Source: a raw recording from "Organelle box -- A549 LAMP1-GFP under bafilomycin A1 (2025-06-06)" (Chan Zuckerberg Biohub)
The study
Live A549 human lung adenocarcinoma cells, endogenously GFP-tagged at LAMP1 (a lysosome marker), were given bafilomycin A1 (5 or 50 nM), which blocks lysosomal acidification, or DMSO vehicle, and imaged from about 3 h or 20 h after treatment. The collection holds nine fields for each of six conditions; fields of one well may overlap and are not independent replicates.

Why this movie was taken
It is a vehicle control from well 01: uninfected cells, DMSO added 20 h before the first frame, no bafilomycin. Top left, LAMP1-GFP; top right, brightfield (one plane); bottom left, nuclear stain; bottom right, merge (GFP green, nuclei magenta). Only 4 frames, at 20, 21.65, 22.65 and 23.65 h after treatment, so cells can move, divide or detach unseen between them. Spinning-disk confocal; GFP is a maximum projection that may not span the cells' whole depth. 0.349 µm per pixel. Fluorescence is reduced in size and shown at fixed contrast with gamma 0.7; the brightest parts can saturate. Bleaching, drift and focus are uncorrected. This field was not chosen for what it shows and may be uneventful.

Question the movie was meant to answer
In vehicle-treated cells, what do the LAMP1-GFP signal, nuclei and cell shape look like, and do they change over these four time points?

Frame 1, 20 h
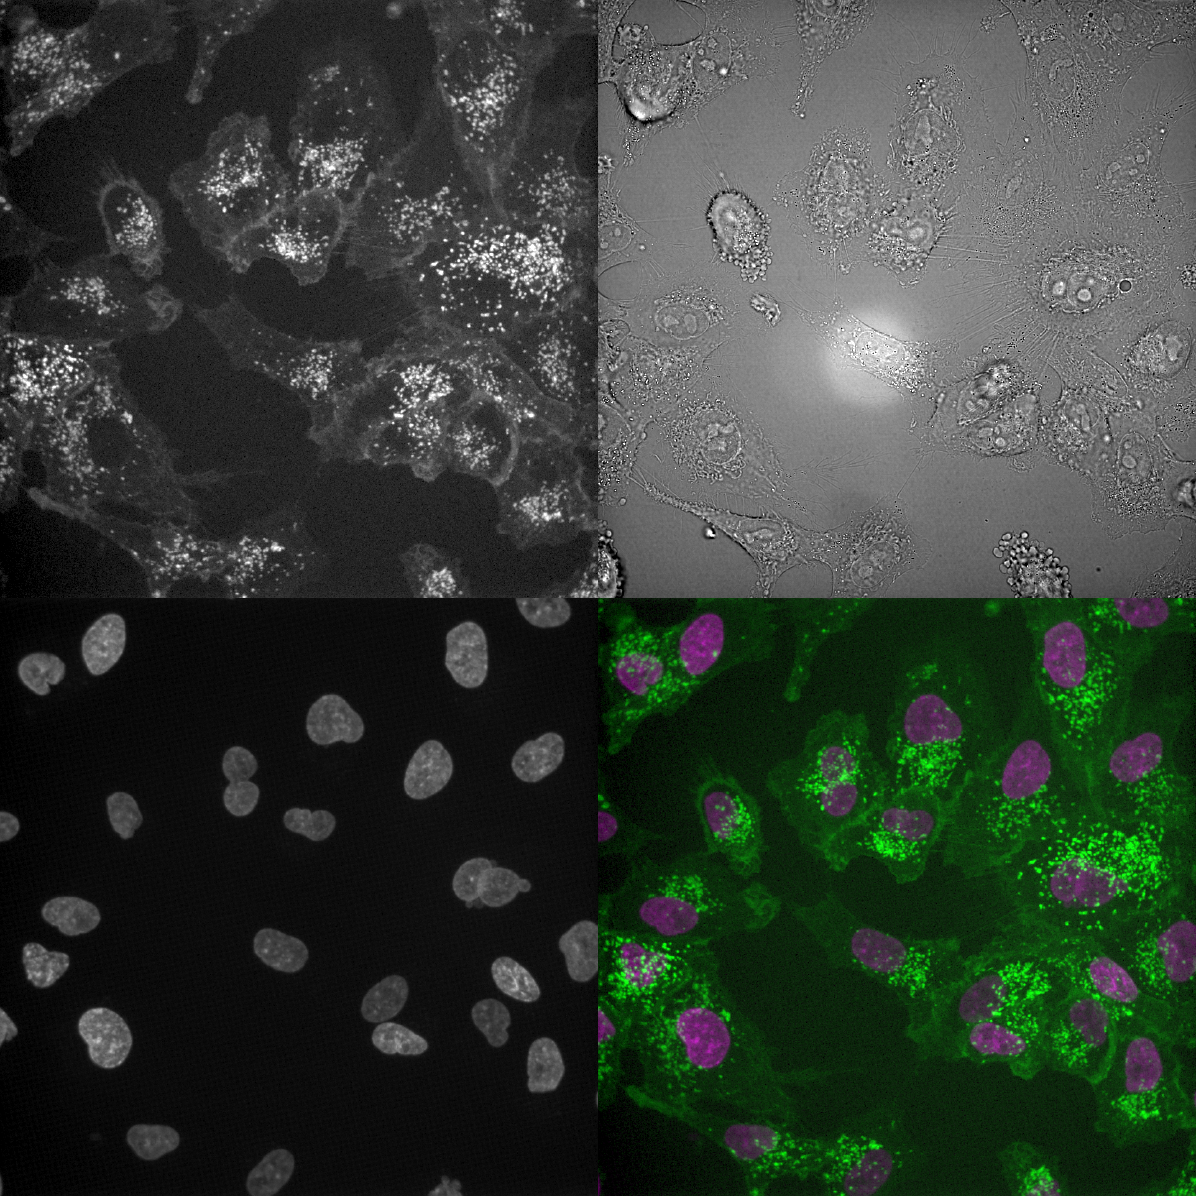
These A549 lung carcinoma cells carry GFP on endogenous LAMP1, a heavily glycosylated membrane protein that marks lysosomes and late endosomes. Normally the V-ATPase pumps protons into these organelles so that hydrolases can digest endocytic and autophagic cargo, while dynein and kinesins move them along microtubules toward the cell centre or periphery. Bafilomycin blocks that pump; these cells received only DMSO, so they provide the baseline. LAMP1 reports where lysosomal membrane is and how much there is, not its pH.

At 20 h most cells are spread and attached, and they keep many small, separate LAMP1 puncta gathered beside one face of the nucleus, probably around the microtubule-organizing centre, with fewer toward the edge. Fainter LAMP1 outlines lamellae and thin fibres, consistent with a small pool at the plasma membrane. Lysosomal load varies: one large cell, with two overlapping, budded nuclei, holds an especially dense, wide field of puncta.

Nuclei look interphase, with no condensed mitotic chromosomes, but several are notched, bilobed or paired, suggesting earlier division errors or cytokinesis failure, common in cancer lines. A few cells are compact and blebbed, notably one at the lower edge beside a small, irregular nucleus, so some may be stressed or dying even without drug.

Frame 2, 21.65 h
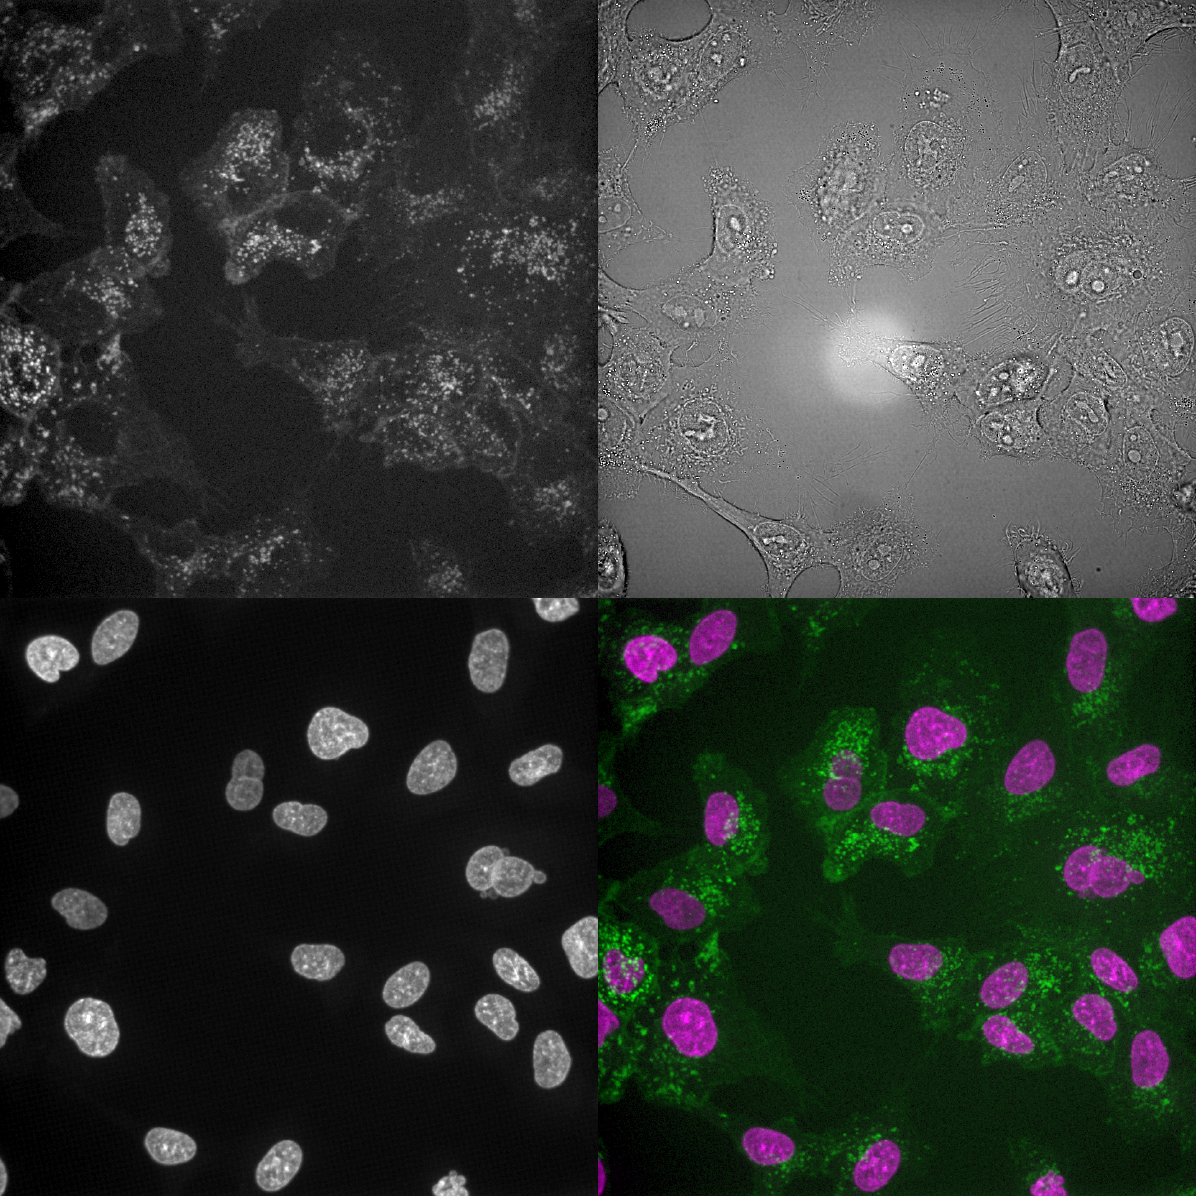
The cells keep adhering, spreading and moving without drug, and several recover a flatter shape. The small rounded cell at the left has spread into an elongated form, the domed cell of the upper-left pair has flattened, and the blebbed cell at the lower edge has lost most of its blebs. That weakens my suggestion that it was dying, though its nucleus remains irregular. The central cell's nucleus has moved about 12 µm toward the neighbouring cluster while a thin process trails behind, consistent with actomyosin-driven migration.

Lysosomes have rearranged in some cells: in the upper central cell, LAMP1 puncta packed below the nucleus have extended into a crescent along its flank, though most still lie below. Microtubule transport and the change in cell shape probably both contribute.

LAMP1-GFP fades unevenly. Around nuclei on the right, in ground that an adjacent imaged field also covers, puncta keep about 43% of their contrast, against about 64% elsewhere. Extra light and bleaching probably explain much of this; focus may add to it, so it is not evidence of lysosome loss. Nuclear stain is brighter, perhaps from continued dye uptake. Tracked nuclei remain interphase, and the paired and budded ones persist with no visible division.

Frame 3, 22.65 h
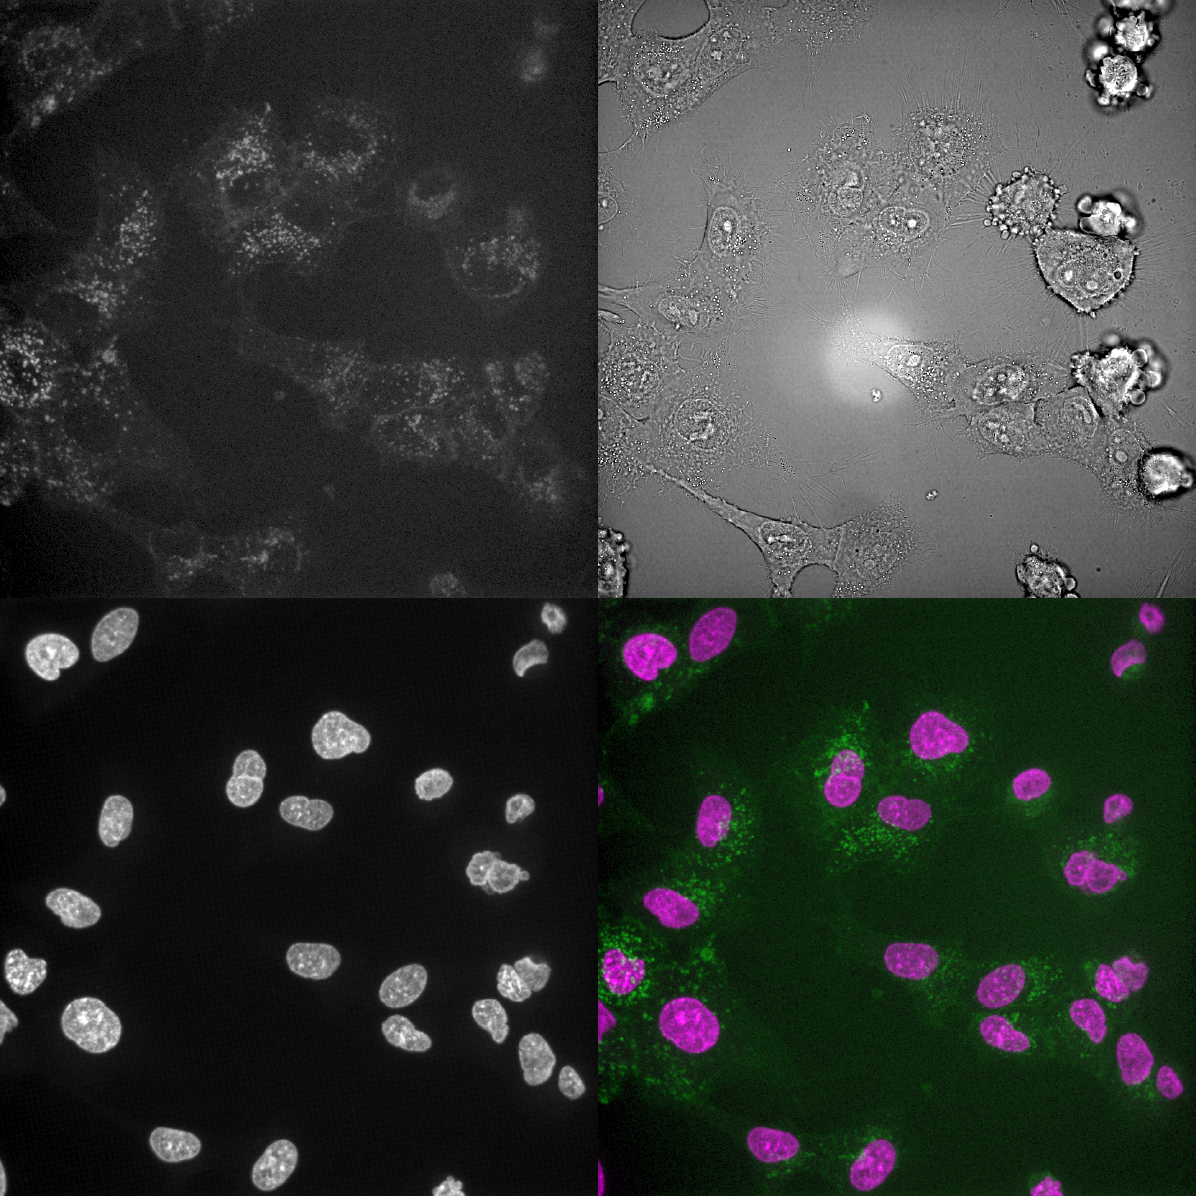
Many cells along the right side have pulled in and rounded up within an hour, while most at the centre and left, and part of the lower right cluster, stay spread. Several now bleb strongly, and the large cell with overlapping, budded nuclei has contracted into a compact body fringed by retraction fibres, its LAMP1 puncta gathered closer to the nuclei. Probably actomyosin contraction has overcome adhesion, with blebs forming where membrane separates from the cortex; in HeLa cells, partial loss of adhesion triggers ROCK-dependent interphase rounding that also leaves retraction fibres (PMC10165398).

Tracked nuclei in these cells cover roughly 35 to 60% less area and are wrinkled or crescent-shaped. In other cells, a lamina that is smooth during spreading folds when the cell is round (PMC10308086). None shows mitotic chromosomes, so this is not division rounding. Early apoptosis is possible, but clear nuclear fragmentation is absent.

The rounding cells lie mostly in the strip shared with an adjacent imaged field, where LAMP1-GFP had already faded most. That makes light damage the likeliest local cause, though weakened attachment remains possible; bafilomycin cannot explain it. The lower-edge cell is blebbing again, so its earlier recovery was temporary. LAMP1-GFP dims further even in spread cells, consistent with bleaching or focus.

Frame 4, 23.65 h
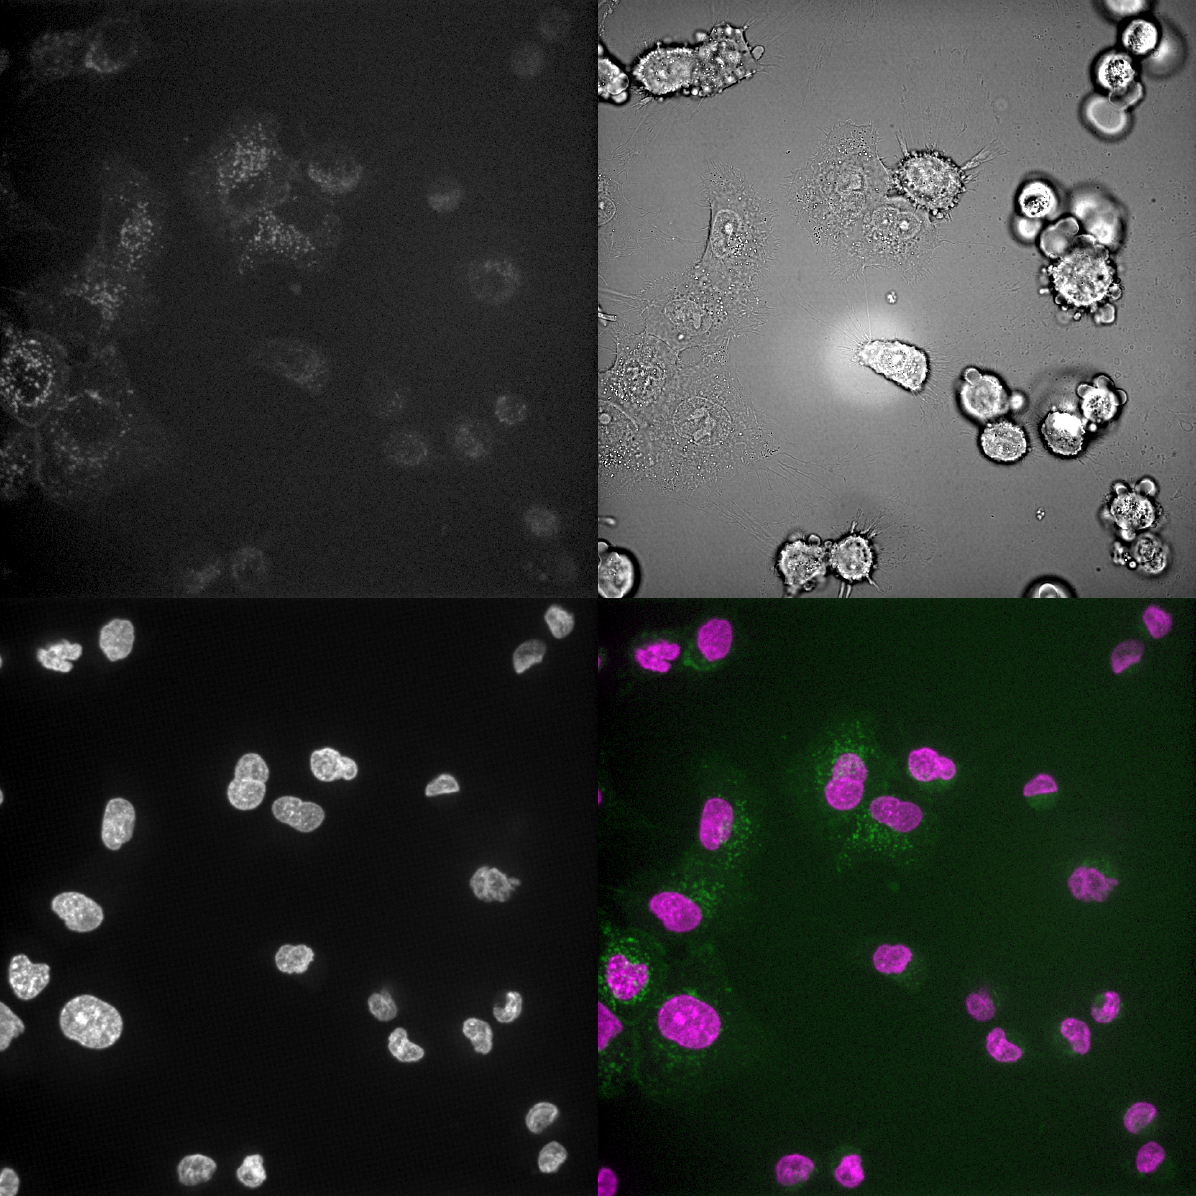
Contraction has spread leftward: the rest of the right-hand cluster, the central migrating cell, the lower pair, the upper-left pair and one of the upper trio have all pulled in within the hour, some leaving retraction fibres. All seven nuclei tracked in the strip shared with the adjacent imaged field have now lost more than a quarter of their area, against five of eleven elsewhere. This graded order fits cumulative light damage, perhaps sensitized by the DNA dye, with cells differing in dose and sensitivity. Collapse outside the strip shows that double imaging is not strictly required, and no light dose was recorded.

The cells that rounded first now carry large, smooth blebs, and one nucleus beside the large multinucleate cell has left the focal range where a blurred, raised body sits, so that cell has probably lifted off. Their nuclei are small and creased, some half-moon or crescent-shaped. In the contracted trio cell, a shallow nuclear shoulder has pinched into a distinct lobe. Dying is now more plausible, but no nucleus has clearly fragmented, and no death marker is present.

Rounded cells show LAMP1 as a compact haze; stacking or lost focal depth could explain this, so it does not show lysosomal rupture. Several left-hand cells and two of the trio stay spread with distinct puncta and unwrinkled, though sometimes lobed, nuclei. Only they still resemble a healthy vehicle baseline.

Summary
LAMP1 sits in the membrane of lysosomes and late endosomes, which acidify through the V-ATPase and move along microtubules. At 20 h, most of these undrugged A549 cells were spread, with separate LAMP1 puncta clustered beside interphase nuclei, several of them lobed or paired. By 21.65 h, the compact left-hand cell had respread, the lower-edge cell had lost most blebs, the central nucleus had advanced about 12 µm, and puncta in one upper cell had extended along its nucleus. Adhesion and probably lysosome transport were therefore still active.

Adhesion then failed in stages. By 22.65 h, many cells on the right had contracted and blebbed, probably because actomyosin tension overcame their attachments. By 23.65 h, contraction included the rest of the right-hand cluster, the upper-left and lower pairs, the central cell and one of the upper trio, while earlier-rounded cells carried large, smooth blebs. Nuclei shrank and creased as cells lost their spread shape. No mitosis was visible. Light damage is the likeliest cause, though untested; dying is plausible but unproven, and bafilomycin cannot be the cause.

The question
The movie answers this partly. The 20 h frame shows the vehicle appearance best: punctate, mostly perinuclear LAMP1, faint cell outlines and mostly spread cells, though a few already bleb. The 21.65 h frame largely keeps that state, although LAMP1-GFP has faded. Cell shape clearly changes at 22.65 and 23.65 h, when rounded cells also show smaller, creased nuclei and compact LAMP1 haze. Several left-hand cells and two of the upper trio keep spread shapes and distinct puncta to the end. LAMP1-GFP dims even in spread cells, but bleaching and focus prevent any conclusion about LAMP1 amount. Collapse is not a fixed property of vehicle cells: in the same well the adjacent field collapses almost completely and a second field mostly, while a third stays largely spread, as does a vehicle field first imaged at 3 h. A 50 nM bafilomycin field at 20 h also stays mostly spread, so late frames here would mislead as a drug control.

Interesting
1. Collapse follows fading. The right-hand 40% of this field was also imaged as part of an adjacent field, and LAMP1 puncta there lost contrast fastest before the cells rounded. Across 18 tracked cells, those that faded most by 21.65 h had the greatest nuclear shrinkage by 23.65 h (rank correlation 0.74). I am fairly confident of the link, less so that light causes it, because focus and early stress could also dim GFP. Compare unimaged, dye-free, low-light and non-overlapping wells; caspase and membrane-integrity dyes would distinguish apoptosis, lytic death and reversible detachment.

2. Nuclei deform as cells round: one in the upper trio goes from a shallow shoulder to a pinched lobe between 22.65 and 23.65 h, and others become half-moons. I am confident of the shape change, less so of its cause: folding of a slack lamina, as in other rounded cells (PMC10308086), pressure from blebs or early apoptosis. Lamin imaging, caspase reporters and myosin inhibition could separate these.

3. Lysosomal load does not simply track with survival. The multinucleate cell with the densest puncta contracts early, while a punctum-rich left-hand cell stays spread. Two cells are weak evidence, and the first lay in the doubly imaged strip. Measure initial LAMP1 load and nuclear number against time to rounding at matched light dose, and use galectin-3 recruitment to test for lysosomal damage.

